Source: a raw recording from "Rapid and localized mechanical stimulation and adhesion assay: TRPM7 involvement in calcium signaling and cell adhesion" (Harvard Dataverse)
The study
The authors vibrate the gel beside single human umbilical vein endothelial cells (HUVECs) with a glass probe and follow intracellular calcium. One series varies gel coating; the other compares siRNA against the channel TRPM7 with non-targeting siRNA.

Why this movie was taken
It is one of many single-field recordings, not chosen as an example, collected to compare conditions. This one is a non-targeting siRNA control (dish 1, cell 3; siRNA 2 days earlier) on fibronectin-coated 20 kPa polyacrylamide at 37 C. Left: DIC. Right: same field, YPet/ECFP ratio of the Cameleon calcium sensor, higher meaning more calcium (log scale: blue <=1.5, cyan 2.0, green 2.7, yellow 3.7, red >=5). Brightness follows sensor fluorescence; colour in dim areas is unreliable. Widefield 40x; pixel size not recorded (about 0.4 µm, inferred). 27 unevenly spaced frames over 558 s: every 30 s to 180 s (frames 1-7), a gap, every 6-10 s from 287 to 378 s (frames 8-21), then every 30 s. The stimulus (about 207 Hz, probe about 6 µm from the cell edge per the paper) falls in the 180-287 s gap; it is not filmed and the probe position is not logged. Fluorescence was smoothed and background-subtracted, without bleach or drift correction.

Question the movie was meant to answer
Does the cell's calcium ratio differ before and after the stimulus, and if so where, when and for how long?

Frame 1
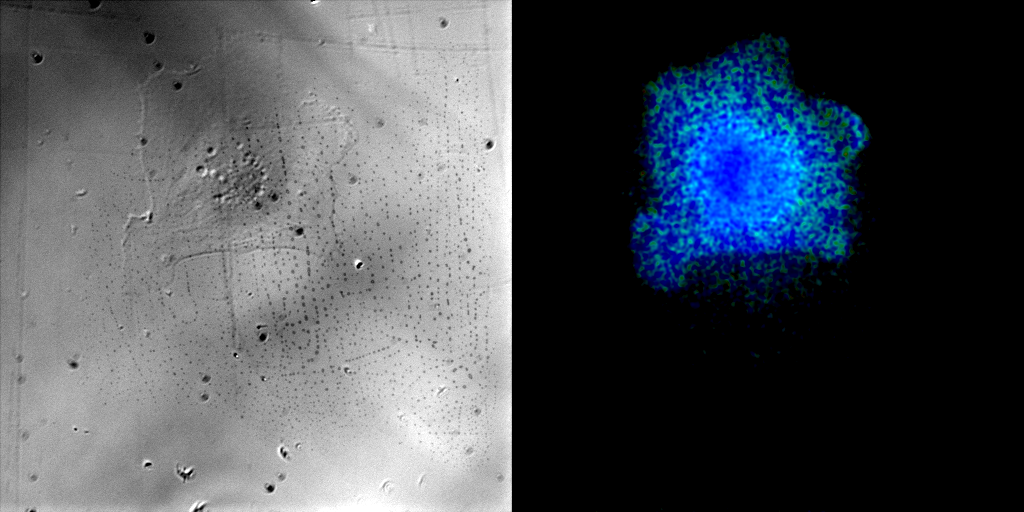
This is a single human endothelial cell, held by integrins to fibronectin on a soft gel. In endothelium generally, PMCA and SERCA pumps keep resting cytosolic calcium near 100 nM, thousands of times below the level outside, so opening membrane channels or ER IP3 receptors can raise it within seconds. The vibrating probe will shake the gel, and adhesions and actomyosin should carry that strain to mechanosensitive pathways, possibly including TRPM7. The non-targeting siRNA should leave TRPM7 expressed, making this cell a reference for the knockdown.

The cell is well spread and probably under contractile tension: its lower margin arches inward between corners, as expected when actomyosin pulls between anchored adhesions. A wrinkled lobe at the right suggests a ruffling lamella, and granules or vesicles crowd the thick cell centre around the presumed nucleus.

Calcium appears to be at rest, with the Cameleon ratio mostly between about 1.5 and 2 and no coherent hotspot or wave. The ratio is lowest over the central region, perhaps because of the nucleus or sensor background rather than truly lower calcium. The speckled, apparently higher periphery is thin and dim, so it is not evidence of local calcium entry. One frame cannot show whether this baseline is stable; the frames up to 180 s will test that.

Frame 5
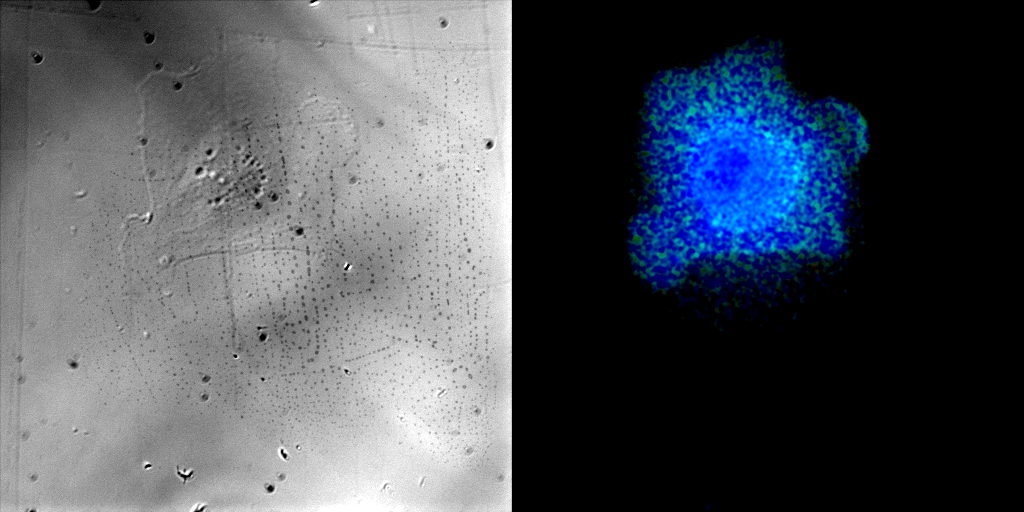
The cell holds its calcium at rest: across all five frames the Cameleon ratio stays near 1.5 to 2, with no rise or travelling wave larger than the speckle flicker. Pumps are probably balancing a small leak through the membrane and ER. Frames 30 s apart could miss a brief spike, however. By the logged intervals this frame falls at about 120 s rather than 86 s, still before the stimulus.

The low-ratio centre and slightly higher flank beside it persist in every frame, so this pattern is a stable feature of the cell or sensor, not a passing signal. Peripheral speckles appear in new places each time, supporting noise rather than local entry.

The cell is still active mechanically. The right-hand lobe's folds soften and shift, consistent with actin-driven ruffling, and central vesicles rearrange, perhaps by motor transport, though a small focus change could contribute. The arched margin and corners hold, so adhesion and tension seem steady.

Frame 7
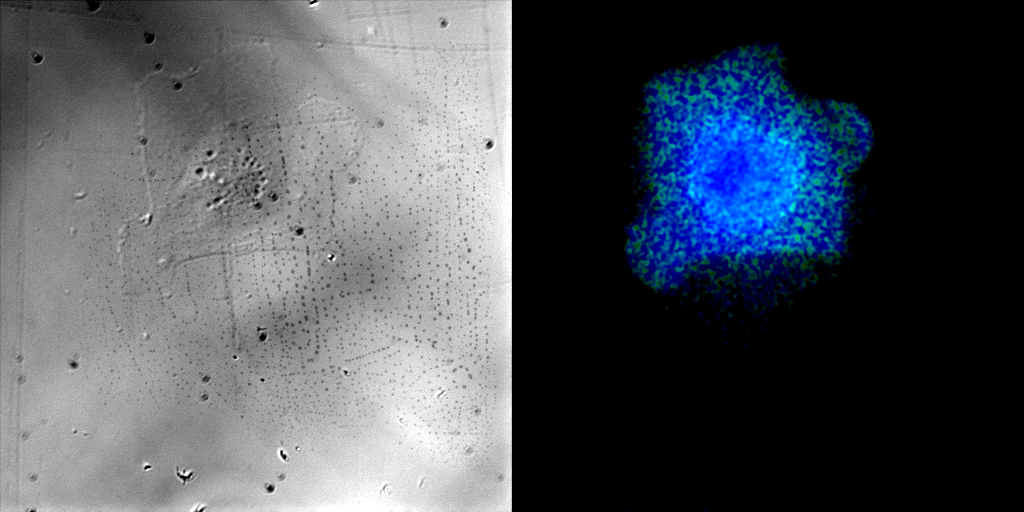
The cell ends its baseline with calcium still at rest. By the logged intervals this is frame 7, at about 180 s, the last view before the unfilmed stimulus. The Cameleon ratio stays near 1.5 to 2, and the low centre and slightly higher flank persist with no spreading rise. Three minutes without a visible transient suggest that extrusion and ER uptake still balance the leak, so a coherent later rise should stand out, although sampling every 30 s cannot exclude short spikes.

The lamella keeps remodelling without a matching calcium change. The right-hand lobe loses the brighter rim it had at the previous note and rounds slightly outward, as if a thick ruffle, holding more sensor, flattened into a thin protruding sheet, probably through branched-actin growth. The fold at the left corner also shrinks, while the arched lower margin holds. Any later change in shape alone therefore cannot be credited to vibration.

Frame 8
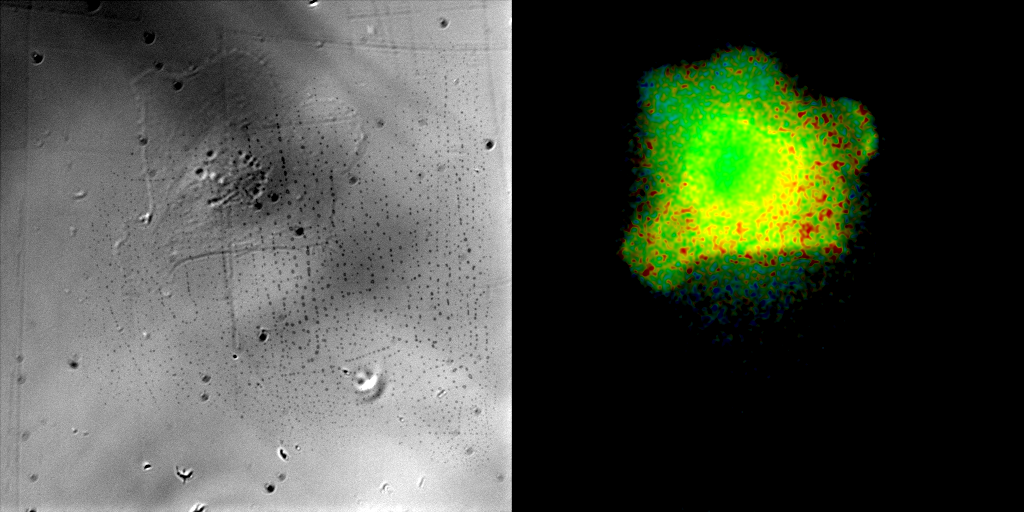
The cell's calcium is now high throughout. By the logged intervals this is frame 8, at about 287 s, the first view after the stimulus. The Cameleon ratio reaches about 2.7 even in the bright, reliable centre and about 3.3 around it, against roughly 1.55 and 1.7 at rest, far beyond baseline flicker. Vibration is the likely trigger, but one frame cannot give the onset, origin or peak.

The lower-right cytoplasm reads about 3.6, the upper-left margin only about 2.8. This might mark a side nearer the strain or with stronger entry, or a rise still spreading. Speckles in the thin edge are partly noise, but the difference survives averaging. The low centre persists on the raised background, so it remains a nuclear or sensor feature.

A cell-wide rise probably combines entry through stretch-sensitive channels, possibly including TRPM7, with IP3-receptor release from the ER; this image cannot separate them.

The cell has also changed shape locally during the unfilmed gap. The thin corner at the top of the cell, which was already creeping inward before the stimulus, has withdrawn by roughly 8 µm and left a rounded margin, while the right lobe has advanced by about 2 µm and carries a new ridge. Whether strain, calcium or ongoing lamella turnover drove this is unknown. The arched lower margin holds, so there is neither detachment nor gross contraction.

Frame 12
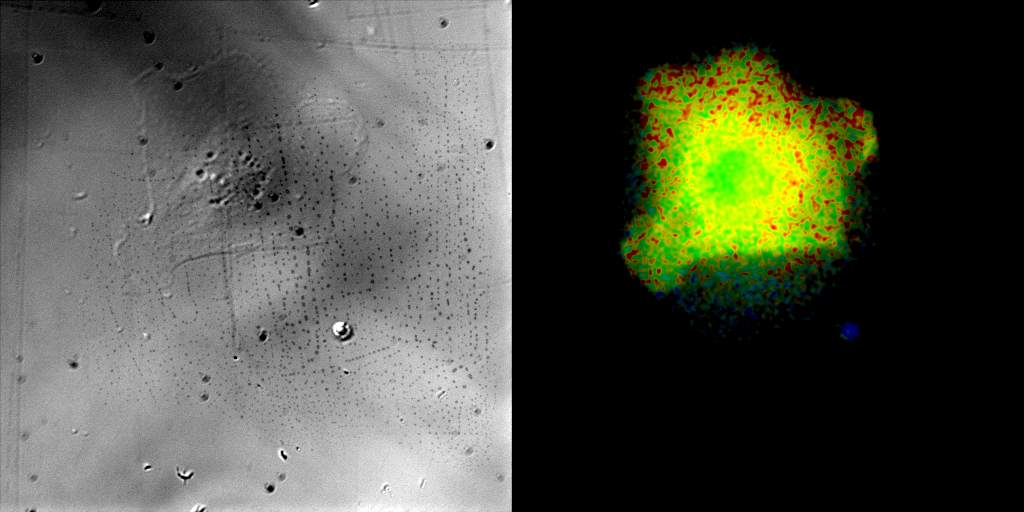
The cell completes its calcium rise and then begins to clear it. At 287 s the upper-left margin lagged, but one frame later, about 6 s on, it climbs from about 2.8 to 3.85 and matches the rest, while the cytoplasm around the low centre reaches about 3.8, and 4.0 on the right flank. The earlier frame therefore caught the rising phase, and its gradient was probably a wave spreading from the lower right rather than a lasting regional difference. Its origin remains unfilmed, and this may not be the side nearest the probe.

Such quick filling suggests regenerative ER release through IP3 receptors, seeded by calcium entering through stretch-sensitive channels. In HUVECs given a similar gel vibration, removing external calcium abolished most responses, whereas emptying the ER or blocking phospholipase C left mainly local ones (PMC3203865). This cell was not tested in that way, and the movie does not isolate a role for TRPM7.

Over the next three frames the ratio first hangs near its peak, then falls to about 3.5 around the centre by 312 s, probably as SERCA and PMCA outpace waning release. The right flank reads about 5 to 9% above the left; most of this is the offset of about 4% already present at rest. Calcium remains well above baseline everywhere. The cell edges barely move during these frames, so the peak brings no visible contraction.

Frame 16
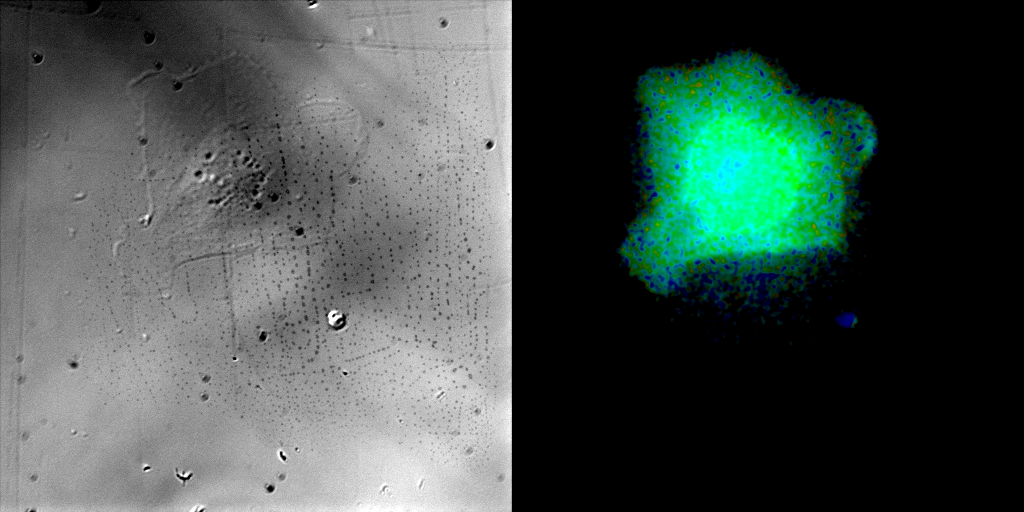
The cell is now clearing its calcium quickly and nears rest without a second release. From 312 to 341 s by the logged intervals, the Cameleon ratio falls at every step, from about 3.5 around the centre to about 2.3. SERCA and PMCA probably exceed release and entry, with mitochondrial uptake perhaps helping. Calcium still sits clearly above the pre-stimulus level of about 1.7, so recovery is incomplete.

The decline is cell-wide and synchronous rather than a retreating wave. The left and right flanks, the upper-left margin that filled late and the lower right that filled early each lose half of their rise at about 330 s, within roughly a second of one another. Clearance therefore looks equally strong across the cell, and the slightly higher right flank is the same small offset seen at rest, not lingering entry. The low centre falls in step with its surroundings, so the nuclear region, if that is what it is, follows the cytosol. Slow calcium unbinding from the sensor may stretch the apparent decay; bleaching is an unlikely cause, because the ratio drifted by only about 1% through the baseline.

The arched margin and corners hold, so adhesion survives with no visible gross contraction. The fold at the upper-left margin sharpens into a clear ridge, but earlier ruffling makes a calcium effect uncertain.

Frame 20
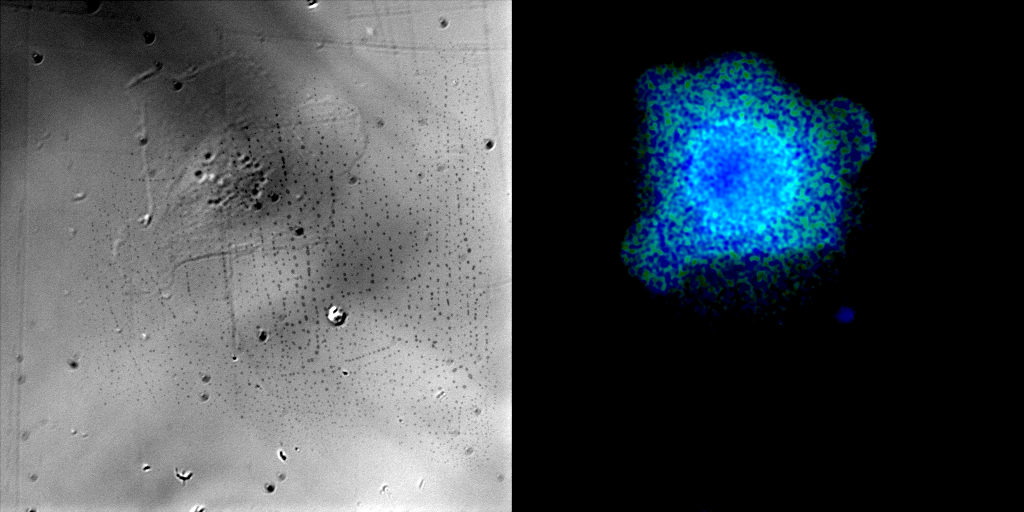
The cell has brought its cytosolic calcium close to its resting level, but not quite back. By the logged intervals, from 341 to 371 s, the Cameleon ratio around the centre falls from about 2.3 to 1.8, against about 1.7 before the stimulus, leaving roughly 5% of the rise still to clear. The fall is fastest early and shallower at each later step, the excess shrinking with a time constant near 20 s, as expected when SERCA and PMCA lose drive as calcium nears their resting set point.

Both flanks keep falling together, and the right stays a few percent above the left as it does at rest, which argues against lasting local entry. No second rise appears, so the response so far is one transient, raised for at least about 80 s. The low centre lies over a smoother oval framed by the vesicle cluster, as expected for a nucleus, although sensor exclusion or autofluorescence could contribute to the low ratio.

The ridge at the upper-left margin becomes longer, straighter and sharper, probably continued ruffling, while the arched margin holds.

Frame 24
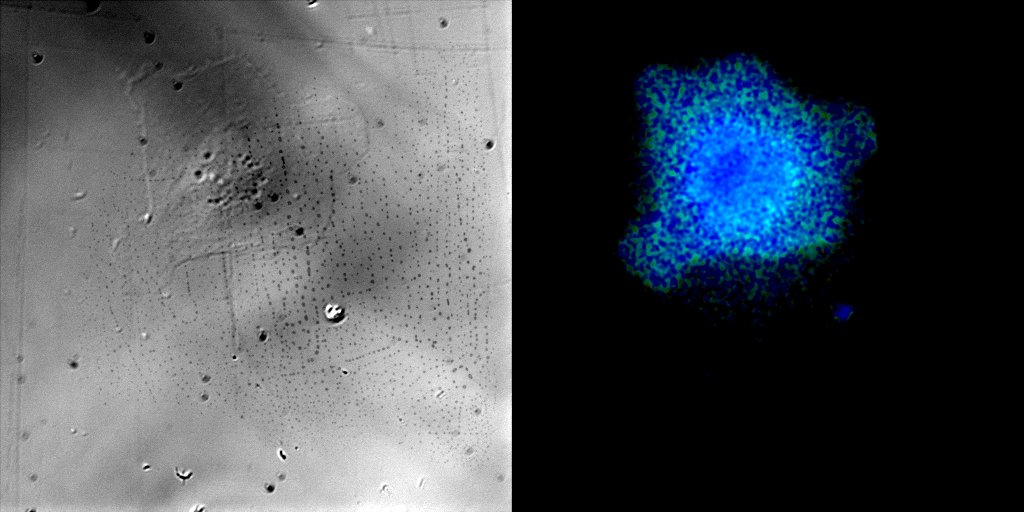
The cell clears nearly all of its remaining calcium and then holds a steady level. By the logged intervals this frame is at about 468 s. The Cameleon ratio around the centre eases from about 1.8 at 378 s to 1.74 by 408 s, then changes by no more than about 1% over the next two 30 s steps. This is only a few percent above the pre-stimulus 1.7, so a small residue may persist. SERCA and PMCA probably again balance the resting leak, although slow sensor unbinding could account for part of this last decline.

No second rise or lasting hotspot appears, which fits one self-ending transient rather than sustained entry or continuing oscillation; brief spikes could again fall between frames. The low centre persists as before.

The membrane keeps remodelling at this near-resting calcium. The upper-left ridge, still crisp at 408 s, kinks and then flattens and fades, and the right lobe dims and becomes more angular, probably through ruffle turnover and lamella thinning. The arched margin holds, suggesting that the main adhesions survived the stimulus.

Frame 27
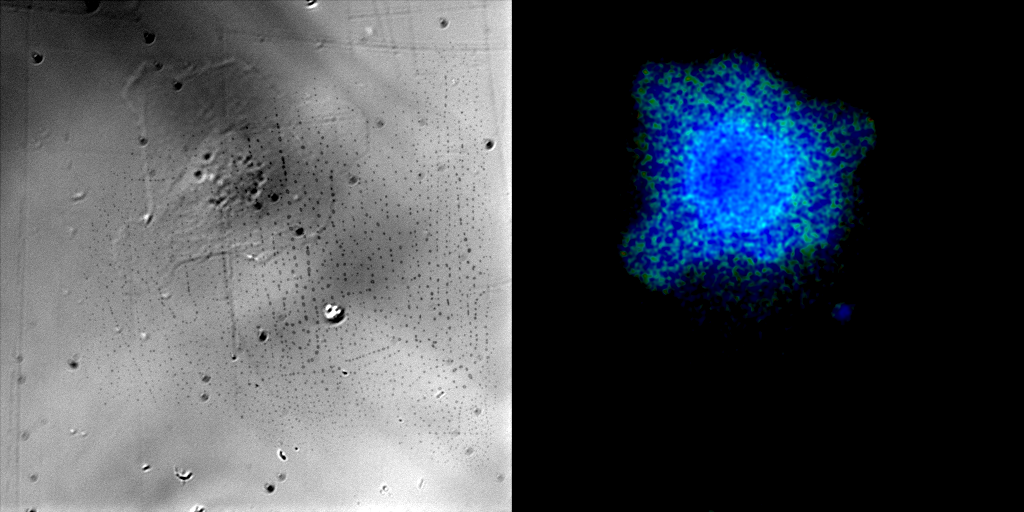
The cell keeps its calcium at rest to the end of the recording. The Cameleon ratio around the low centre settles from about 1.75 at 498 s to 1.72 in the last two frames, within about 1% of the pre-stimulus value, with no second transient. SERCA and PMCA probably hold the resting balance again, and any stimulus-opened entry has closed or become too small to detect. The low centre also returns to its own resting depth, about 10% below its surroundings, rather than deepening.

The edges keep remodelling without a calcium change. The upper-left corner refolds, a fold rises on the arched lower margin from 498 s and brightens to 558 s, probably by actin-driven ruffling, and the right lobe thins and draws back by about 2 µm. The upper margin now lies roughly 7 µm inside its position at the start, after a retreat that began before the stimulus. The cell stays spread, so it survives without visible detachment.

Over the movie, calcium rises cell-wide, reaches a ratio of about 4 on the right flank at 293 s, loses half of the rise by about 330 s and is close to rest by 371 to 408 s. Vibration remains the likely trigger, but the unfilmed onset leaves spontaneous release possible, and testing TRPM7 requires the knockdown cells.

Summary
This endothelial cell keeps cytosolic calcium low by balancing leak with extrusion and ER uptake, and can raise it quickly through membrane channels and ER release. Times follow the logged intervals. From 0 to 180 s calcium stays at rest, with a Cameleon ratio of about 1.7 around a centre near 1.55, while the lamella ruffles. At 287 s, the first view after vibration, calcium is already high: about 3.3 around the centre, 3.6 toward the lower right and 2.8 at the upper-left margin. About 6 s later the upper-left margin catches up and the ratio reaches about 3.8 around the centre and 4.0 on the right flank. This speed suggests regenerative IP3-receptor release triggered by stretch-sensitive entry, the sequence supported by inhibitor experiments on vibrated HUVECs (PMC3203865), although neither is isolated here. Calcium then falls together across the whole cell, to about 3.5 at 312 s, 2.3 at 341 s and 1.8 at 371 s, probably through SERCA and PMCA. It is about 1.74 by 408 s and 1.72 at 558 s. The cell remains spread, with no gross contraction or detachment, but a thin corner of its upper margin withdraws by roughly 8 µm during the unfilmed gap and the upper margin continues to retreat slowly.

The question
The movie answers this partly. The ratio clearly differs: frames 1-7 (0 to 180 s) are flat to about 1% near 1.7, whereas frames 8-9 (287 to 293 s) show a cell-wide rise to about 3.8 to 4, led by the lower right. Frames 10-21 show the fall, with half of the rise gone by about 330 s and roughly 95% by 371 s; frames 22-27 (408 to 558 s) stay within a few percent of rest. Calcium is therefore visibly raised for at least 80 s. Onset and any earlier peak are lost in the unfilmed gap, so latency, origin and full duration remain unknown. Vibration is the likely cause, but one cell without a sham stimulus cannot exclude spontaneous release: another non-targeting cell in this series (2011-01-10 D2-C6) shows a second cell-wide rise about 240 to 270 s after its stimulus gap, with no further stimulus logged. Nor can one cell show TRPM7's role: two other non-targeting cells (2011-01-03 D1-C2 and 2011-01-10 D1-C2) show only a small rise on average, and a TRPM7-knockdown cell (2011-01-10 D2-C1) responds strongly.

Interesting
First, calcium rises later at the upper-left margin than at the lower right, yet every region loses half of its rise within about a second of 330 s. Calcium release therefore probably spreads from one side, while clearance is uniform. I am fairly sure of the pattern, but not of the starting point. Faster imaging through the stimulus, with the probe moved to the opposite side and PLC or ER release blocked, would test whether the wave starts beside the probe.

Second, a low-ratio centre persists at rest and at the peak, over a smooth oval framed by the vesicle cluster. It rises and falls with the cytosol, so it is probably the nucleus, though sensor exclusion or autofluorescence could contribute. The pattern is certain, its identity is not. A nuclear dye, a nuclear-targeted sensor and end-point calibration would separate these.

Third, a ridge sharpens at the upper-left margin as calcium falls (about 312 to 371 s), then flattens after 408 s, and the upper corner withdraws during the gap that contains the stimulus. Calcium might promote local actin remodelling, but ruffling and slow retreat before the stimulus make this link weak. LifeAct imaging with BAPTA loading and sham controls could test it.

